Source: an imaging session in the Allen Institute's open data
# A glance changes which inhibitory cells respond: Sst cells in the visual cortex of a mouse that gave up its task

A mouse sits still while the same photograph flashes in front of it. An inhibitory neuron in its primary visual cortex answers every flash, roughly tripling in brightness. Then the eye jumps sideways by about ten degrees, and the cell goes quiet. Three seconds later the eye jumps back, and the cell resumes. Nothing on the screen has changed.

The neuron is a somatostatin (Sst) interneuron, a type often pictured as adding up activity over a wide patch of cortex and returning a blanket of inhibition. The Sst cells in this session were more particular than that suggests. Each had its own favourite pictures, and the favourites often changed with the direction of gaze. Body movement acted differently, enlarging the responses of nearly all the cells together. And more than half of the responsive cells answered the second showing of a picture more strongly than the first.

## The circuit and the experiment

Other work has established the wiring. Sst cells in the upper cortical layers are excited by local pyramidal neurons and inhibit pyramidal dendrites in return. They tend to prefer large stimuli (Dipoppa et al., 2018) and high contrast. They also inhibit, and are inhibited by, a second class of interneuron, the VIP cells, which prefer weak stimuli (Millman et al., 2020). Sst activity thus helps set how strongly a pyramidal cell responds to what arrives on its dendrites.

Here 18 Sst-labelled cells were imaged for 75 minutes, 275 µm deep in primary visual cortex, at about the base of layer 2/3. The animal was a five-month-old female, head-fixed on a running disc. The cells carried the calcium indicator GCaMP6f, so activity is given as the percentage rise in fluorescence over rest (ΔF/F), an indirect measure of firing.

For an hour, one of eight natural photographs flashed for 250 ms every 750 ms. Now and then the picture changed, and a prompt lick earned water; licking too early postponed the change. About 4% of flashes were omitted. Five minutes of grey screen came before and after, followed by ten repeats of a 30-second film. The pictures were familiar from 22 earlier sessions.

The mouse hardly performed. For ten minutes it licked impulsively, in bouts about four seconds apart, and after five free rewards it caught 4 of 12 changes. It then missed all of the remaining 295. The session therefore says nothing about successful detection. It offers instead a long stretch of quiet viewing, with the mouse still for 90% of flashes and only its eyes moving much. Unless stated otherwise, flash responses come from the last 48 minutes of the task, and summary values are medians across cells.

## 1. The cells are nearly silent until there is a pattern to see

Fifteen of the 18 cells responded clearly to the flashes. Their signals began to rise about 75 ms after a picture appeared (50 to 115 ms across cells) and peaked just after it vanished. The best picture evoked 29% ΔF/F in the typical cell and 109% in the strongest. A typical cell gave at least half its best response to three of the eight pictures, and seven different pictures were some cell's favourite. The eighth was almost ignored, evoking 9% of the best response, although one cell answered it well.

The typical cell was strongly active, above 30% ΔF/F, for less than 0.1% of the time on the grey screen, 10% of the time during flashes and 34% during the film. Thirteen of the 15 reached a higher peak in five minutes of film than in the whole hour of pictures. The film's continuous, moving image is the likely reason. The mouse ran more during it, but the cells were active just as often when it sat still.

This is the behaviour expected of feedback inhibition, which switches on only when the surrounding pyramidal cells are well driven. A low rate of steady firing could have escaped the indicator.

## 2. Gaze decides which cells a picture recruits

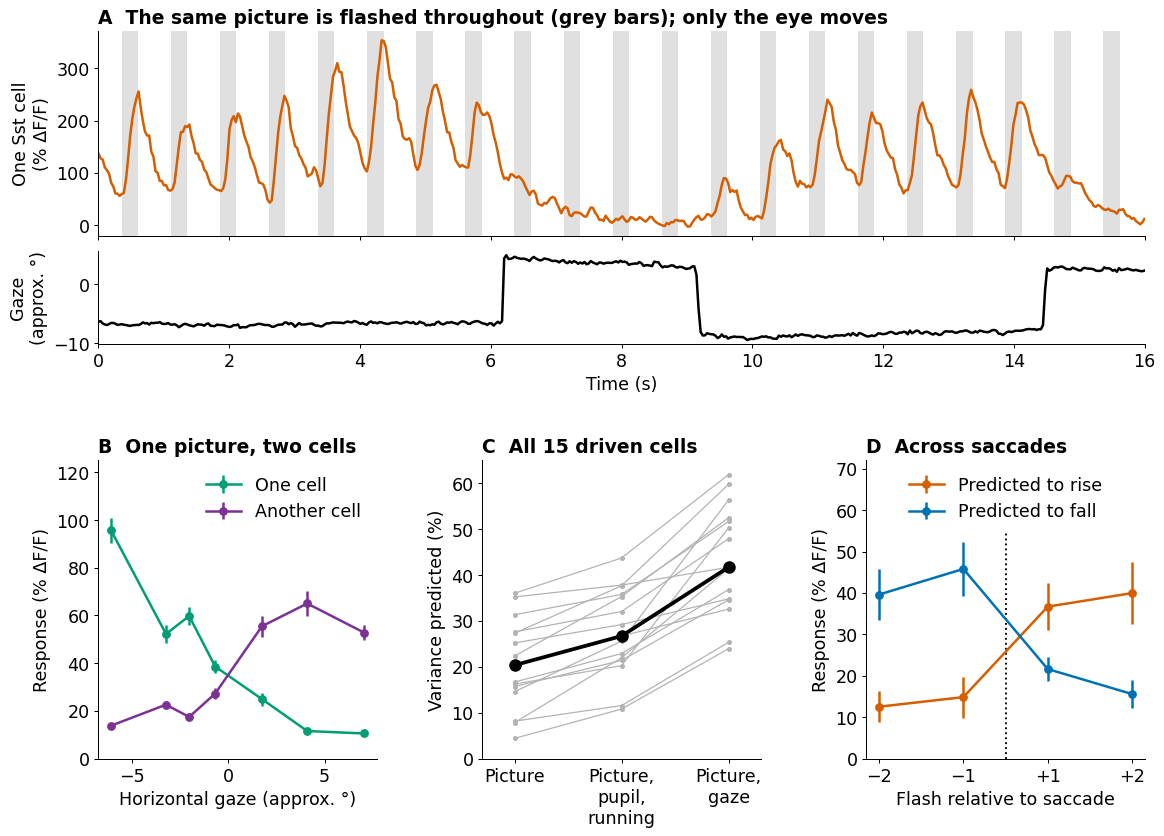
The eye made about four saccades a minute and drifted slowly between them, covering roughly 15° horizontally and 8° vertically. These angles are estimates, since the eye camera was not calibrated.

Such modest shifts transformed the responses. The cell in panel A, the most striking case, gave an average of 68% ΔF/F to its favourite picture when the eye pointed to one side and 1% when it pointed to the other. The two sides were only about 9° apart. For another picture, the same shift took one cell from 69% down to 12% and a second from 18% up to 61% (panel B).

The effect was general. Picture identity alone predicted 20% of a cell's flash-to-flash variance in held-out trials. Picture together with pupil size and running predicted 27%. Picture together with gaze predicted 42% (panel C), and all 15 cells did better with the true gaze than with gaze records shifted in time. A cell's pattern of preferences across the eight pictures was highly repeatable at one gaze direction (correlation 0.92) and much less so between directions (0.45). Nine of the 15 cells changed their favourite, about twice as many as sampling noise would produce.

Saccades provide a natural experiment. On 25 occasions the eye jumped cleanly between two flashes of the same picture while the mouse sat still. Cells predicted to gain clearly from the new position, judging by other trials, went from 14% to 38% ΔF/F. Those predicted to lose clearly went from 43% to 19% (panel D). Most of the change was present on the very next flash. Predicted and observed changes correlated at 0.73, whereas shuffled saccades never exceeded 0.37.

Arousal and slow drift are poor explanations for opposite changes in different cells within a second. The effect also survived allowing for pupil, running, brain motion, elapsed time and light from surrounding tissue. Nor did the cells simply signal eye position. In the typical cell, most of the predictive power of gaze came from effects that differed from picture to picture, and gaze had little relation to activity on the grey screen.

The probable mechanism is plain: the eye slides a different part of the photograph onto each cell's receptive field. Cells within 100 µm of one another tended to gain and lose together as gaze shifted (mean correlation 0.26), whereas cells more than 200 µm apart hardly did (0.06). That is expected if cells in different places look at slightly different parts of the screen. Yet the likeness was loose, and two of the seven closest pairs showed none. This hints that the cells draw on selected sets of pyramidal inputs, but a local average sharpened by a firing threshold could also be sensitive to gaze, and receptive fields were not mapped.

The population's message depends on gaze too. The 15 cells identified the picture on 82 to 91% of single flashes when gaze stayed on one side, against a chance level of 12.5%. A readout learned on one side scored only about 50% on the other.

## 3. Responses grow on the second flash, and one gap sets them back

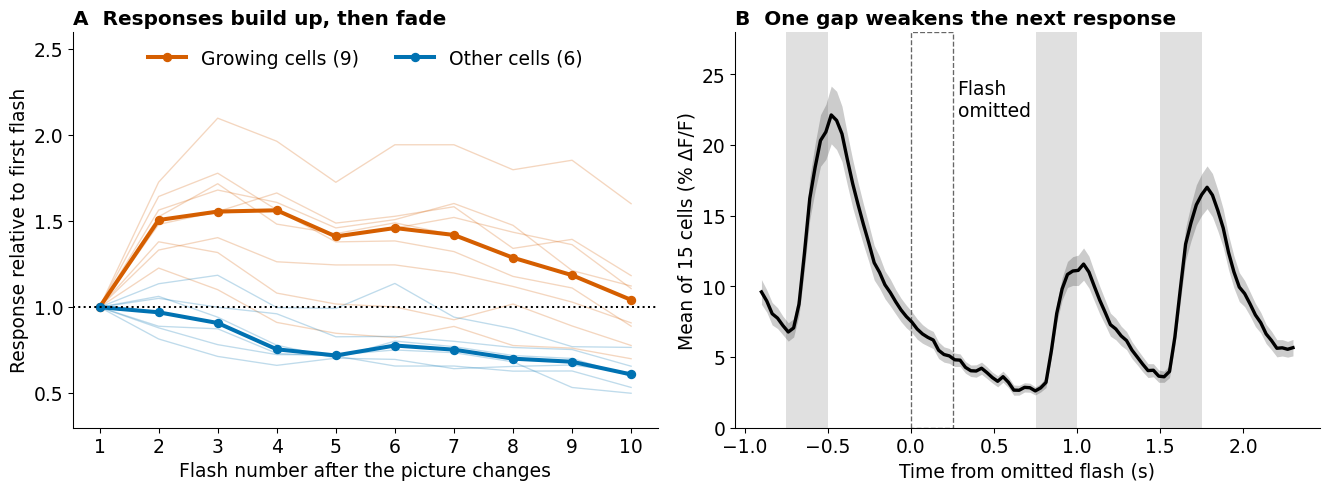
Visual neurons commonly respond most to a new stimulus and less to repeats. Nine of the 15 cells did the reverse at first. Across 255 picture changes, their response to the second flash was 1.3 to 1.7 times their response to the first. Four cells showed no clear difference, and two declined by 11 and 17%. Each cell kept its style: the ranking of cells in the first half of the quiet period matched that in the second (correlation 0.84).

A slower decline followed in every cell, so that the tenth flash evoked 65% as much as the third. In the growing cells, then, activity peaked one to two seconds after the moment the mouse had been trained to report. The change itself brought no lull, however. Compared with the last flash of the old picture, the first flash of the new one evoked 0.9 times as much in the growing cells and 1.6 times as much in the other six.

Omitted flashes drew no response from these 15 cells, but they left a mark. A longer pause might be expected to let an adapted cell recover. Instead, the flash after an omission evoked only 60% of the usual response, with all 15 cells reduced. One flash later they were back to about 90%.

Part of this may belong to the indicator, which responds more steeply when calcium is left over from the previous flash. Among flashes with similar leftover signal, the growth shrank from about 1.6 to 1.3 times and nearly vanished in two of the nine cells. The loss after an omission shrank from 40% to 26%, and was then as large in the other cells as in the growing ones. The two effects are therefore probably real but smaller than they look, and they need not share a cause.

Two known mechanisms could contribute. Excitatory synapses onto Sst cells strengthen with repeated use (Stachniak et al., 2023), though this is usually measured over intervals much shorter than half a second. And in this same task, VIP cells ramp up when a familiar picture is omitted (Garrett et al., 2020), which would leave them poised to suppress the next Sst response. Neither was observed directly here. A mixture of growing and declining Sst cells has also been reported during sustained stimulation, with about a third growing (Heintz et al., 2022).

## 4. Movement enlarges the visual response but does not replace it

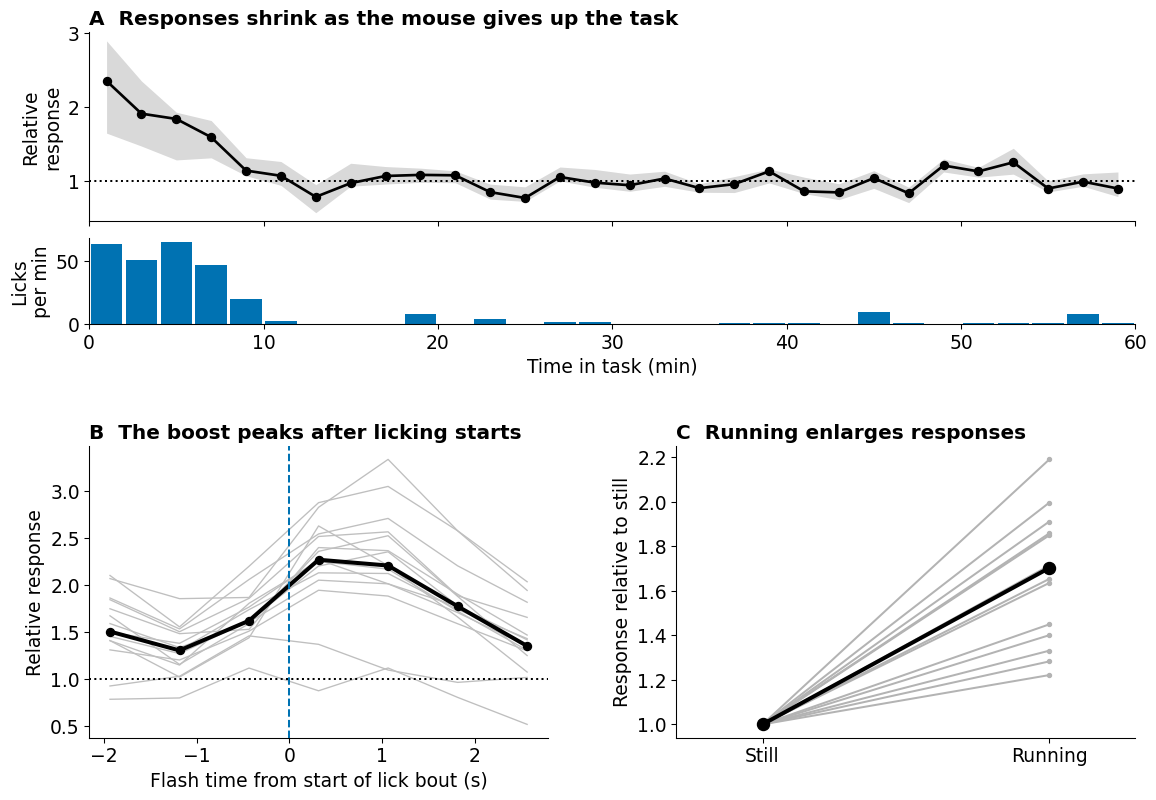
During the ten minutes of impulsive licking, responses were 1.7 times those to the same picture at the same gaze later on. They began at more than double, fell as the licking died away, and then stayed roughly level for 50 minutes (panel A). Fourteen of the 15 cells showed this early excess. Fading of the indicator cannot account for it, since the largest signals of the session came at the end, during the film.

It is tempting to call this sustained attention, but much of it came and went with each act of licking. Across 127 lick bouts, responses were 1.3 times the quiet level about a second before the first lick. They reached 2.3 times on the flash just after it and subsided within three seconds (panel B). Each bout came with a jerk of the running disc and a 10% widening of the pupil, so tongue, body and a brief surge of arousal cannot be separated. The boost is unlikely to be brain motion, because the 12 omitted flashes that fell near licks produced no signal.

Action is not the whole account either. In the first three minutes even flashes far from any lick evoked roughly doubled responses, and the few licks late in the session brought little boost (1.2 times). Motivation, or slow adaptation to the flashing itself, probably played a part.

Running was rare, covering 4% of flashes in the quiet period, but its effect was uniform in sign. With picture and gaze accounted for, responses were 1.7 times those at rest (95% interval 1.3 to 1.9). Individual cells ranged from 1.2 to 2.2, and none was suppressed (panel C). Eye tracking often failed during running, and counting all running flashes regardless of gaze gave about 1.5 times. Yet 50 seconds of running in front of the grey screen raised the same cells by less than 1% ΔF/F.

Movement thus behaved like a gain on visual drive, though added input too weak to fire a silent cell would look much the same. This runs against the simplest disinhibition scheme, in which running excites VIP cells and these silence Sst cells. It agrees with reports that running enhances Sst responses when there is a large stimulus to see (Dipoppa et al., 2018). The near-absence of an effect on grey differs from that study, which found a rise there too. Stronger pyramidal input is a likely cause of the gain. So is acetylcholine, whose axons in cortex stay active during locomotion (Reimer et al., 2016).

## 5. Pupil size matters less than it first appears

In the still mouse, responses were 1.4 times larger in the fifth of flashes with the widest pupil than in the fifth with the narrowest. Individual cells seemed to differ enormously, from a 35% fall to a roughly fourfold rise. One could easily have sorted them into arousal-excited and arousal-suppressed types.

But the eye's resting position shifted as the pupil narrowed; vertical gaze and pupil size correlated at about 0.6. Once gaze was accounted for, the typical effect fell to 1.2 times, and the range across cells narrowed to between 0.8 and 1.9. Because the two are entangled, this may discount some true arousal effect. A small, fast effect also remained, with responses about 18% larger during the quickest dilations than during the quickest constrictions.

Much of what looked like a cell's individual sensitivity to arousal could therefore be the picture moving on the retina as the animal relaxed. The pupil was also a poor guide to the session's slow course. It narrowed by about a fifth after the mouse gave up, but regained its early width in the second half hour while the responses stayed low.

## 6. Neighbours share fluctuations that gaze does not explain

From flash to flash the cells tended to be strong or weak together, with a mean pairwise correlation of 0.23 after allowing for the picture. Gaze might have been the hidden cause, but it was not. With gaze accounted for, the correlation was 0.25, and all 105 pairs were positive. It was still 0.22 after also allowing for pupil, running, repetition and brain motion, and the same after stricter removal of background light. On the grey screen, where the quiet cells gave little but measurement noise, it was only 0.06.

Nearer cells were more alike, with a rank correlation of −0.47 between distance and shared variability. Four cells within about 100 µm of one another formed a tight group, correlated at 0.55 against 0.23 for all other pairs; without them the trend with distance was about half as strong. All four were of the kind that grows on the second flash. They were also among the strongest responders, but their cleaner signals did not explain the difference. The group was picked out after the fact and may be the end of a continuum.

The simplest reading is that nearby Sst cells share pyramidal inputs whose response varies from one flash to the next. Electrical coupling between the cells is another possibility.

## 7. One cell works in the gaps

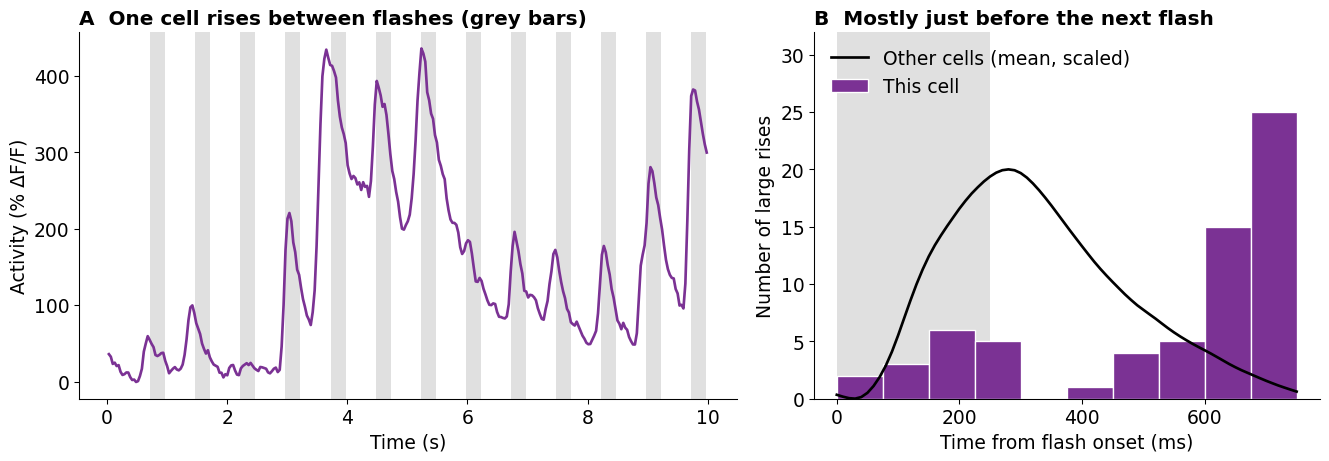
Three cells barely responded to the flashes, and one of them kept the opposite schedule to the rest. It was usually silent but produced 76 abrupt rises during the task, in episodes that reached 500% ΔF/F. Of the 66 rises during ordinary flash cycles, 40 came in the last 150 ms before the next picture, three times the share expected by chance. The other ten came during omissions, where three were expected. Even so, it ignored about 95% of omissions, so it was no dependable detector of them. Its activity was unrelated to that of a conventional cell only 16 µm away, which argues against an optical artefact.

This timing resembles that of VIP cells viewing familiar pictures (Garrett et al., 2020), but it need not mean anticipation. The cell also fired on the steady grey screen, and 31 of its rises occurred during runs of one particular picture. Release from visually driven inhibition, or a late response to the picture's disappearance, would suffice. Its identity is uncertain, because a few percent of the cells labelled in this mouse line are fast-spiking interneurons, a class distinct from both Sst and VIP cells (Hu et al., 2013).

The other two cells were not dead. One responded reliably to the film. Both became active for several seconds after the film ended, when the screen probably went dark, as did one of the flash-driven cells. That happened only once, but it shows that silence during eight photographs says little about what a cell can do.

## What this adds up to

In this one mouse, three influences on Sst activity could be told apart. The pattern on the retina chose which cells responded. The last few seconds of stimulation set whether their responses were growing or fading. Movement, with the arousal that accompanies it, scaled the result by up to about twofold.

If these calcium signals translate into inhibition, which was not measured, then pyramidal dendrites here receive a different pattern of inhibition after each sizeable glance. A new picture would meet about as much inhibition as the faded old one, and more on its second flash. One guess is that the cells divide the work, some restraining new input at once and others clamping down on what persists for a second or two. Testing that would require recording the pyramidal cells alongside, in a mouse that is still playing the game.

